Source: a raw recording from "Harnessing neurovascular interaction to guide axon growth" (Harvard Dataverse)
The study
The authors grow microvessels from human brain endothelial cells (hCMEC/D3, unlabelled) and GFP-labelled human brain vascular pericytes in collagen/hyaluronan hydrogels in microfluidic devices. They study vessel alignment, barrier function and the relation of vessels to axons. No neurons or axons are described in this assay.

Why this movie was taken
It is one of many fields from the barrier assay, in which 4-kDa FITC-dextran is perfused through the gel, outside the vessels, with or without thrombin. This gel is high-hyaluronan, read as cultured without flow, with no thrombin named; day 5 according to the paper. Grey is 488 nm fluorescence, shared by GFP (bright cells) and dextran (diffuse); cells or lumens without dye look dark. Single confocal plane, 39 frames, 92.7 s apart, 0 to 58.7 min, 0.82 µm/pixel. Time 0 is the first frame; perfusion onset and pump rate are unrecorded. Contrast is fixed (gamma 0.7), and images are smoothed and shrunk. The movie is not registered, so gel or focus drift can move cells or take them out of plane. Horizontal seams are artefacts. The field need not contain a lumen, and fields from the same device may overlap.

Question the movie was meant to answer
How does dextran fluorescence change over time in the gel and inside any vessel lumens present?

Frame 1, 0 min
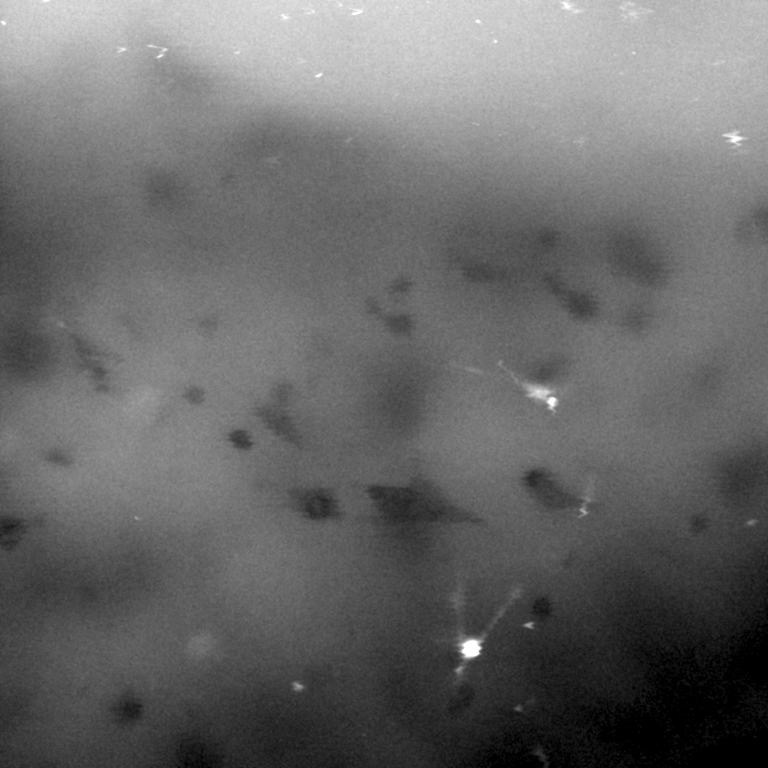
Human brain endothelial cells and pericytes share a collagen/hyaluronan gel here. Endothelial cells can assemble into tubes and seal their junctions, while pericytes extend processes along them and, in brain vessels generally, help stabilise the barrier. The 4-kDa dextran should pass easily through the hydrated matrix but not readily cross intact plasma membranes. Because it is supplied outside the vessels, a sealed lumen should stay darker than the surrounding gel, and a leaky one should fill.

Dextran has probably already entered much of this gel: diffuse signal is strongest along one edge and falls toward the opposite corner, as expected if tracer is spreading from a source beyond that bright edge. Uneven illumination or a tilted gel could contribute, and a single frame cannot separate them.

The unlabelled cells exclude dye, appearing as scattered round, spindle-shaped or clustered silhouettes; blurred ones probably lie outside the focal plane. Some may be dim pericytes. The larger tapered silhouette could be a spread cell, a small group or a short vessel segment, but no continuous wall-bounded lumen is evident. At least one GFP pericyte extends several thin processes from a compact body, and another is elongated beside a dark cell, though contact is unproven. Barrier function cannot yet be judged.

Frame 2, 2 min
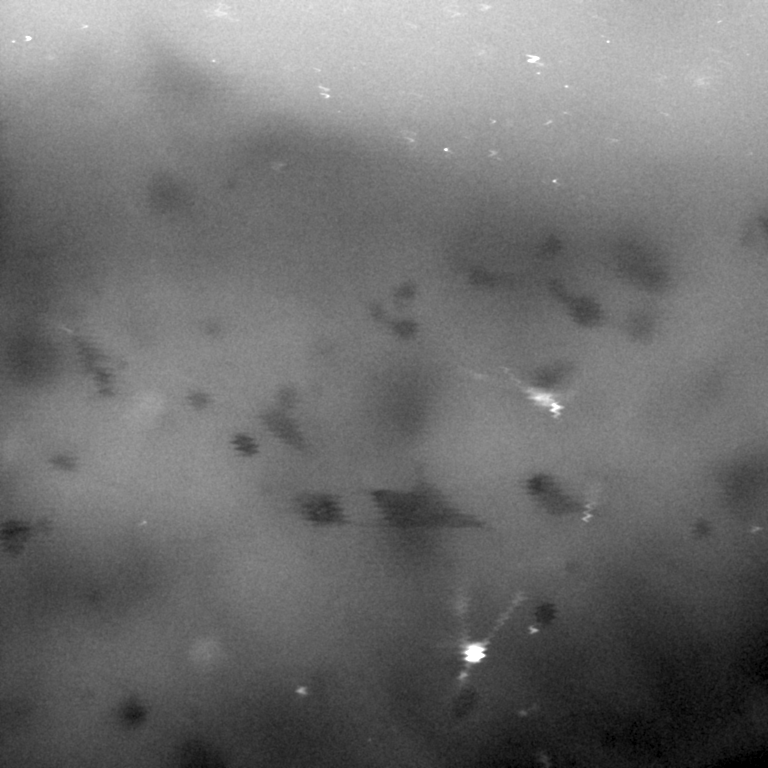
Dextran is probably still spreading into the gel: the corner farthest from the bright edge, nearly black at the start, is now slightly lighter, while the gradient persists. Small dextran typically diffuses on the order of 100-150 µm in 90 s through dilute hydrogel, so a lag at the far side is plausible. The rise is small, however, and a focus change or illumination drift could contribute until it proves sustained.

Bright particles along the bright edge have changed positions completely, while the embedded cells keep their arrangement. That strip therefore probably contains fluid medium, placing the source partly inside the field rather than only beyond it, as I first suggested.

The silhouettes remain darker than their surroundings, as expected for dye-excluding cells, and none visibly fills. The pericytes retain their processes; they and the dark cells shift together, indicating gel or stage drift rather than migration. Without an identifiable lumen, barrier function remains untested.

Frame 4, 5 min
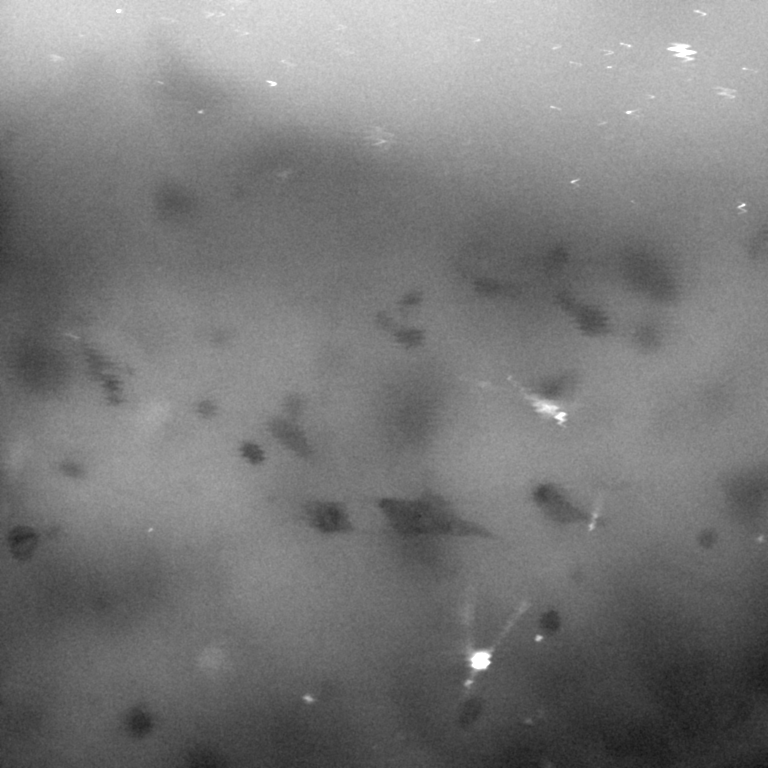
Dextran is still loading the far side of the gel: the darkest corner has lightened again through each successive frame, while the fluid-side strip has hardly changed. That makes a uniform rise in illumination unlikely and favours tracer moving down its gradient, although a slow change of focal depth could still add to it. The remaining slope shows that the gel has not equilibrated, and hyaluronan, dense cell clusters or gel thickness could all shape it.

The unlabelled cells stay darker than the brightening matrix, consistent with intact membranes excluding dextran. One round cell now shows a darker rim around a paler centre, but with drift and scan jitter this is not evidence of filling or of a lumen.

A thin GFP-positive process, probably a pericyte's, lies across the tip of a tapered dark cell; it looks straighter because jitter has eased, not because it grew. The cells again drift together, with no clear migration.

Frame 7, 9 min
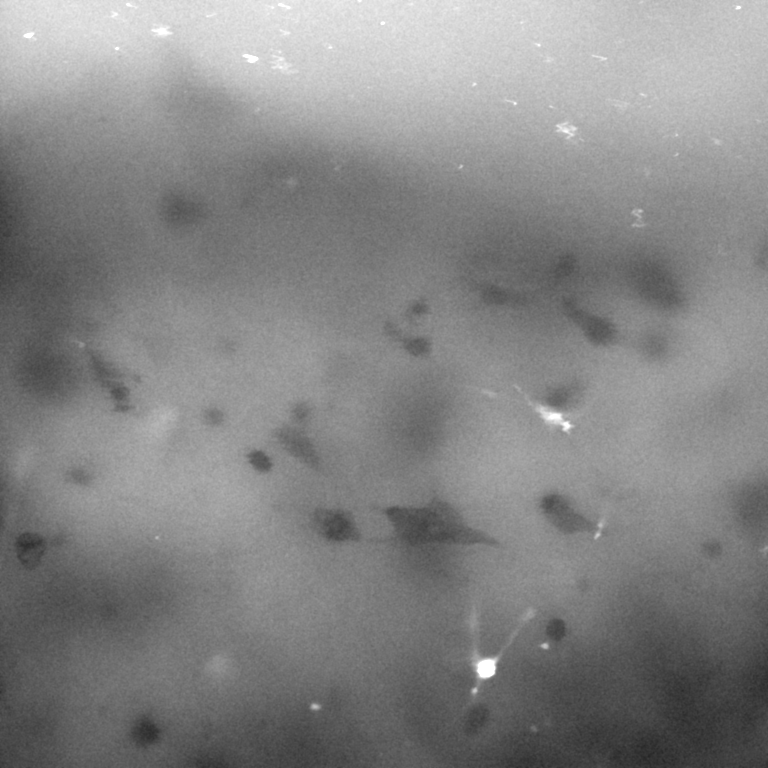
The gel is still taking up dextran: followed beside individual cells to cancel their drift, the mid-field matrix brightens by roughly a seventh over these four minutes, and the far corner proportionally more. The cells and the gel border have shifted together, away from the fluid, but that shift cannot account for the rise. The fluid strip itself has now begun to brighten, by several percent, so a source still rising in concentration, or a shared change in illumination, probably adds to diffusion into the matrix.

My description of one smooth gradient was too simple, because a darker band lies between the fluid strip and the brighter mid-gel. Dye entering from above or below the plane could produce this, as could out-of-focus cell masses or denser matrix blocking light.

The tapered and round cells remain darker than the gel, consistent with continued dye exclusion. The round cell with the dark rim keeps its paler interior with less jitter, so that pattern may be real. Its lower compartment is about as bright as the matrix, so a dye-filled vacuole or cavity, or out-of-plane glow, could explain it. Pericyte processes show no clear growth or retraction, and no vessel lumen is evident to test.

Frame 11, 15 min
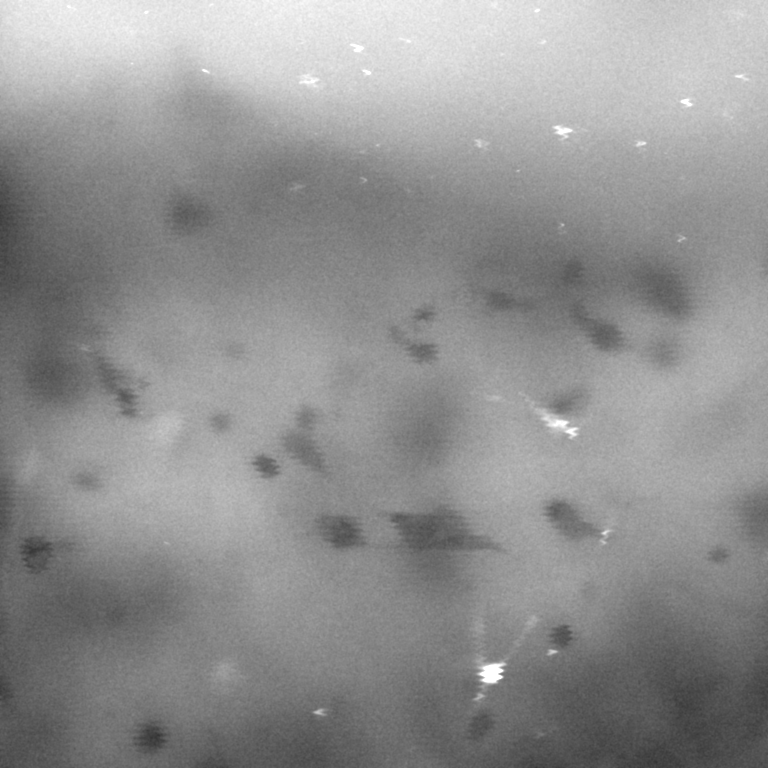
Dextran is still loading the gel, at roughly half its opening rate in the far corner. The matrix around the pericytes and beneath the tapered cell gains about another seventh between 9 and 15 min, and the far corner proportionally more, while the fluid-side gradient and the darker band persist. Diffusion over several hundred micrometres of gel should take tens of minutes, so a long, decelerating approach to equilibrium is plausible. The fluid strip also gains several percent, so a rising source or illumination may contribute.

Of the compact pericyte's two long processes, one has faded while the other keeps its total signal and only looks smeared by scan jitter. A slight change of focus would explain this better than retraction, because both keep their layout. Focus drift therefore remains a rival explanation for part of the rise.

The unlabelled cells stay dark against the matrix, so they probably still exclude dye. Cells and pericytes keep drifting together away from the fluid, with no independent migration. The pale centre of the rimmed round cell is now hard to resolve through jitter, leaving its cause open. No lumen has come into view, so the barrier is still untested.

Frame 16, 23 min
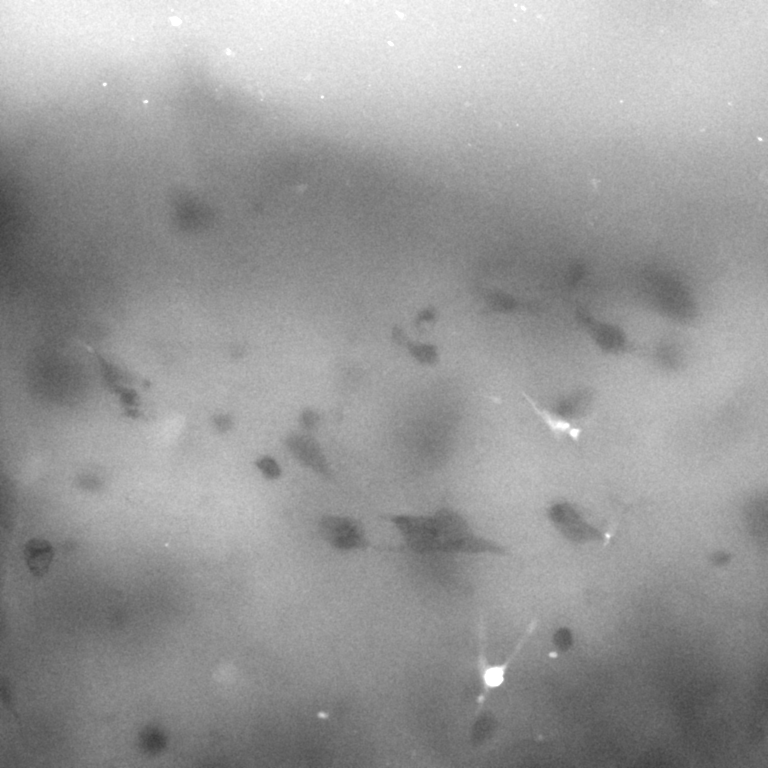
The gel keeps taking up dextran. Matrix beside the pericytes and the tapered cell gains about a tenth between 15 and 23 min, and the dim far corner about a quarter, while the fluid strip gains only a few percent. Uptake is therefore slowing but well short of equilibrium, and the far side is still catching up. The persistent gradient and darker band could also reflect gel thickness, light blocked by cells above, or a continuing source and sink.

One of the compact pericyte's processes is crisp again now that scan jitter has eased, while the other remains faint in the same layout, which suits a slight focus offset rather than retraction. The rimmed round cell again shows a dark rim and a pale compartment. That compartment stays about as bright as the gel outside, so the pattern is probably real, perhaps a dye-holding vacuole or cavity, but it shows no progressive filling relative to the gel.

A faint dark strand links the tapered cell to its neighbour. It was already detectable in the jittered early frames and has moved with both cells, so it is probably a standing thin process rather than a new one. The gap above it is nearly as bright as the surrounding matrix and not enclosed, so barrier function remains untested.

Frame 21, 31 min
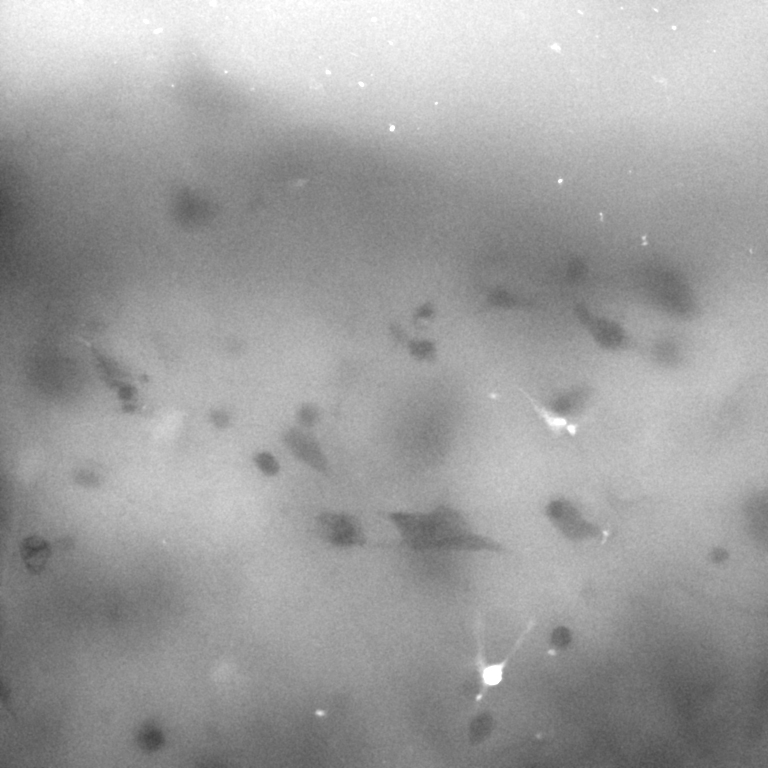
Dextran is still entering the gel, though more slowly. Over these eight minutes the matrix around the cells gains a little under a tenth and the far corner about a seventh, while the fluid strip rises by only a few percent and the unevenness stays. The gel is therefore approaching its source but has not levelled off.

Free particles lie sharply within the darker band, beyond the bright fluid strip, and change position between frames, whereas a faint speck elsewhere in the band stays put relative to the cells. Part of this zone is therefore probably open to fluid at or near the focal plane, so dense matrix alone is a less likely cause; a sloping gel border with shadowing from material above would fit better.

The unlabelled cells remain dark, and the rimmed round cell keeps its paler, divided interior, which suits vacuoles but does not exclude dye inside it. Pericyte processes keep their layout. The shared drift has turned around: cells and pericytes now move back toward the fluid by a few micrometres together, as expected for gel or stage movement rather than migration. The strand beside the tapered cell travels with them, which argues against a fixed seam. No lumen is available to test.

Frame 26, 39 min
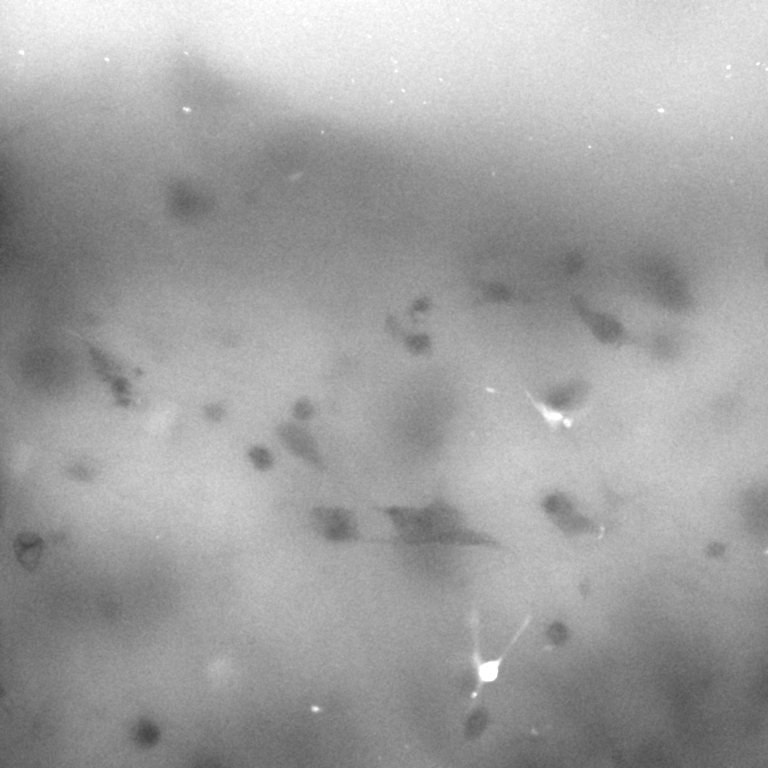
Dextran uptake continues at a low rate. Matrix beside the tapered cell and in the far corner gains about five percent over these eight minutes, while the fluid strip no longer brightens. Gel that still gains beside a steady source suits slow diffusion into the far side, although a small change of focus could add to it; the darker band persists.

The round unlabelled cell beside the compact pericyte loses a little contrast against the gel and its edge begins to soften. The GFP-positive speck next to it and the thin process at the tip of the elongated dark cell fade in the same interval, while one process of the compact pericyte sharpens and a faint cell silhouette emerges nearby. Structures fading and sharpening together point to a slow focal shift or tilt rather than dye entry through a damaged membrane. The cell with the divided interior keeps a pale lower compartment close to the brightness of the gel, which still suits vacuoles and shows no steady filling.

Cells, pericytes and the strand beside the tapered cell move together, about 6 µm back toward the fluid, making a fixed seam less likely as the strand's origin. No lumen is evident, so barrier function remains untested.

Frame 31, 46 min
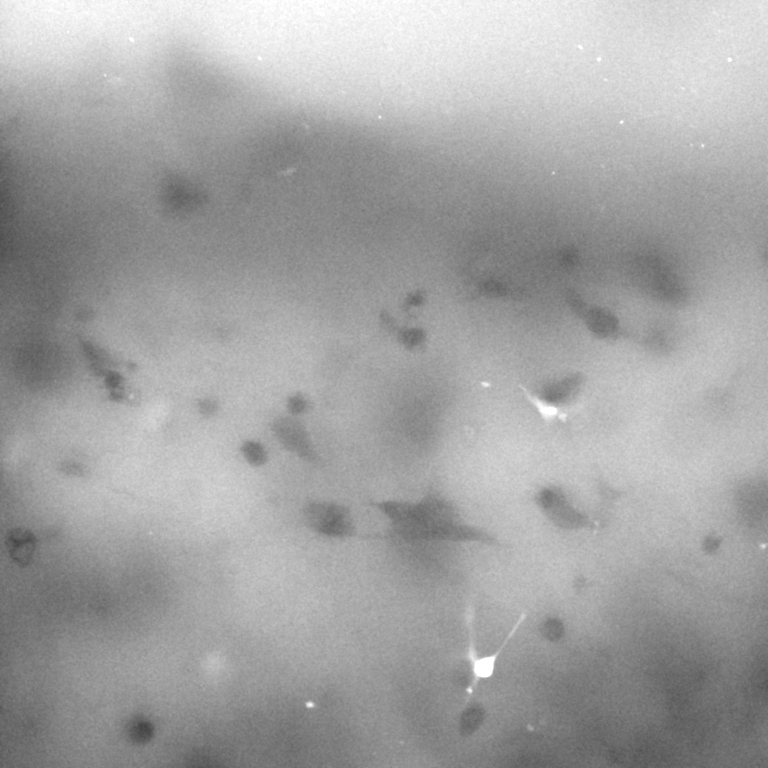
Dextran in the gel still creeps upward. Matrix beside the tapered cell and in the far corner gains about another five percent, while the fluid strip changes by about one percent, so the gel is close to, but only now reaching, a steady distribution. The gradient and darker band persist.

Several GFP-positive structures dim together. The second lobe of the pericyte beside a dark cell loses much of its brightness, the speck next to the round cell almost vanishes, and the thin process at the tip of the elongated dark cell is barely visible, while the compact pericyte keeps its processes and one is sharper. A progressive focal shift explains this better than simultaneous retraction, though one optical plane cannot exclude remodelling. The round cell beside the compact pericyte is evenly dark but more blurred and slightly less contrasted, which fits the same shift and neither supports nor rules out slight dye entry.

The cells continue to drift back toward the fluid, about 5 µm over this interval. Those nearer the fluid move a little farther, perhaps from slight gel deformation or scan distortion, and none clearly migrates independently. The strand beside the tapered cell persists, but the gap it borders is still not an enclosed lumen, so barrier function remains untested.

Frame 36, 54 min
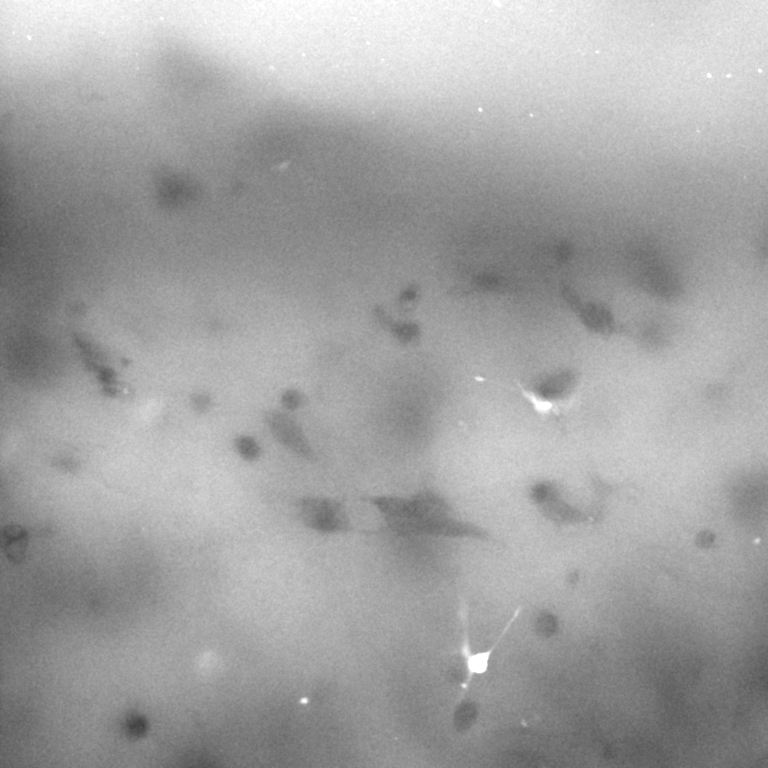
Dextran in the gel levels off. The matrix around the tapered cell and the far corner gain only two or three percent over eight minutes, close to frame-to-frame variation, and the fluid strip, gradient and darker band are unchanged. After nearly an hour such stable unevenness probably reflects gel geometry, optical shading or a maintained source and sink as much as unfinished diffusion.

The round unlabelled cell beside the compact pericyte is slightly paler against the gel, with a softer edge. Because silhouettes elsewhere also sharpen or fade, a small focal shift explains this better than dye entry through a damaged membrane. The other pericyte's second lobe has almost gone and its faint glow follows the edge of its dark neighbour more visibly. That would suit a process hugging the cell, but one plane can prove neither contact nor a change of shape.

Cells and pericytes drift together a few micrometres, partly toward the fluid, without clear independent migration. The gap beside the tapered cell stays about as bright as the surrounding matrix, as expected if it is open gel, and no enclosed lumen is available to test the barrier.

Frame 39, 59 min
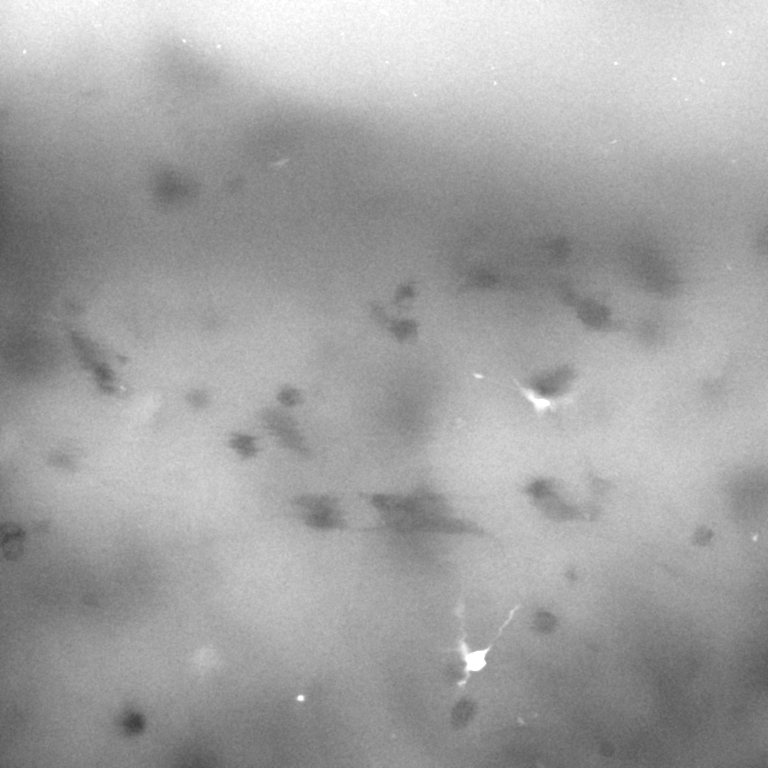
Dextran ends the recording on a plateau. Matrix around the tapered cell and toward the far corner gains no brightness beyond frame-to-frame variation, so entry and loss are probably nearly balanced, or the remaining change is too slow to detect. The persistent slope and darker band still cannot be read as a pure concentration map.

The unlabelled cells remain darker than the matrix, consistent with dye exclusion to the end, and none fills over this interval. The compact pericyte keeps its processes; they turn wavy only in the last frame, when neighbouring cells become ragged too, so scan jitter explains this better than process remodelling. Cells and pericytes again shift together by a few micrometres, partly toward the fluid, without clear independent migration.

Over the hour, the gel gained dextran signal fastest at first and then ever more slowly until about 46 to 50 min, with a brightening source strip and focus drift as possible contributors. Because no enclosed vessel lumen appeared in this plane, the field says nothing about endothelial barrier function.

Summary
Endothelial cells and GFP pericytes are embedded in a collagen/hyaluronan gel, and 4-kDa dextran probably enters from the particle-bearing fluid along one edge. At 0 min the far corner is nearly black. The gel then brightens smoothly, fastest in the first minutes and ever more slowly: matrix below the tapered cell has made about two thirds of its total gain by 23 min, over three quarters by 31 min and nearly all by 46 min. It is level, still uneven, from about 46 to 59 min.

The fluid strip holds steady to 5 min, then brightens by roughly a quarter up to about 31 min and stays flat. Rising source concentration or illumination may therefore explain part of the gel's rise. The far side nevertheless gains proportionally more, and keeps gaining after the strip is flat, which suits diffusion into the matrix.

Unlabelled cells stay darker than the gel, consistent with intact membranes excluding dextran. They brighten in step with it, probably from out-of-focus dye, and none clearly fills. All cells drift together, about 30 µm away from the fluid until about 23 min and then more than 20 µm back. Other fields of this gel drift out and back too, so the motion is not migration. A slow focal shift accompanies the return.

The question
The movie answers the question partly. Dextran fluorescence in the gel rises for about 46 min at a falling rate and then levels off. Because the fluid strip brightens too and focus shifts, the rise cannot be converted into a diffusion rate. Two other fields of the same gel type also level off near 46 min while a third still rises, so a shared source or imaging change may set part of the timing. The lasting slope and darker band may include shading or gel geometry, and loading had begun before time 0.

The lumen half is not answered. No enclosed vessel lumen is evident in any frame; the gap beside the tapered cell is about as bright as the matrix throughout and looks like open gel. Dark solid cells do not measure junctional permeability, so barrier function remains untested.

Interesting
1. The pericyte beside a dark cell appears to change from a two-lobed body to a cup along that cell's edge, as its second lobe fades, mostly from about 25 to 54 min. A GFP speck and a thin process elsewhere fade over much the same period while another process sharpens, so a focal shift is the likelier cause. Confidence in remodelling is low. Registered z-stacks with an endothelial membrane label would test it.

2. One round cell has a dark rim and a divided interior from 5 min onward, until it reaches the image edge. Its lower compartment is about as bright as the gel outside from the first clear view and does not change relative to it. A vacuole or small cavity already holding dye, possibly an early step toward a lumen, would fit; in other 3D cultures endothelial vacuoles fuse to form the luminal membrane (PMC7307772). Dye in a dying cell or out-of-plane glow could also explain it. A viability dye, a membrane label and a second-colour dextran would separate these.

3. A faint dark strand links the tapered cell to its neighbour throughout the movie and moves with them. It is probably real, perhaps a thin endothelial bridge preceding a cord, but it neither grows nor thickens within the hour. Its identity is uncertain. Actin and VE-cadherin staining, or rescanning at another angle, would test it.

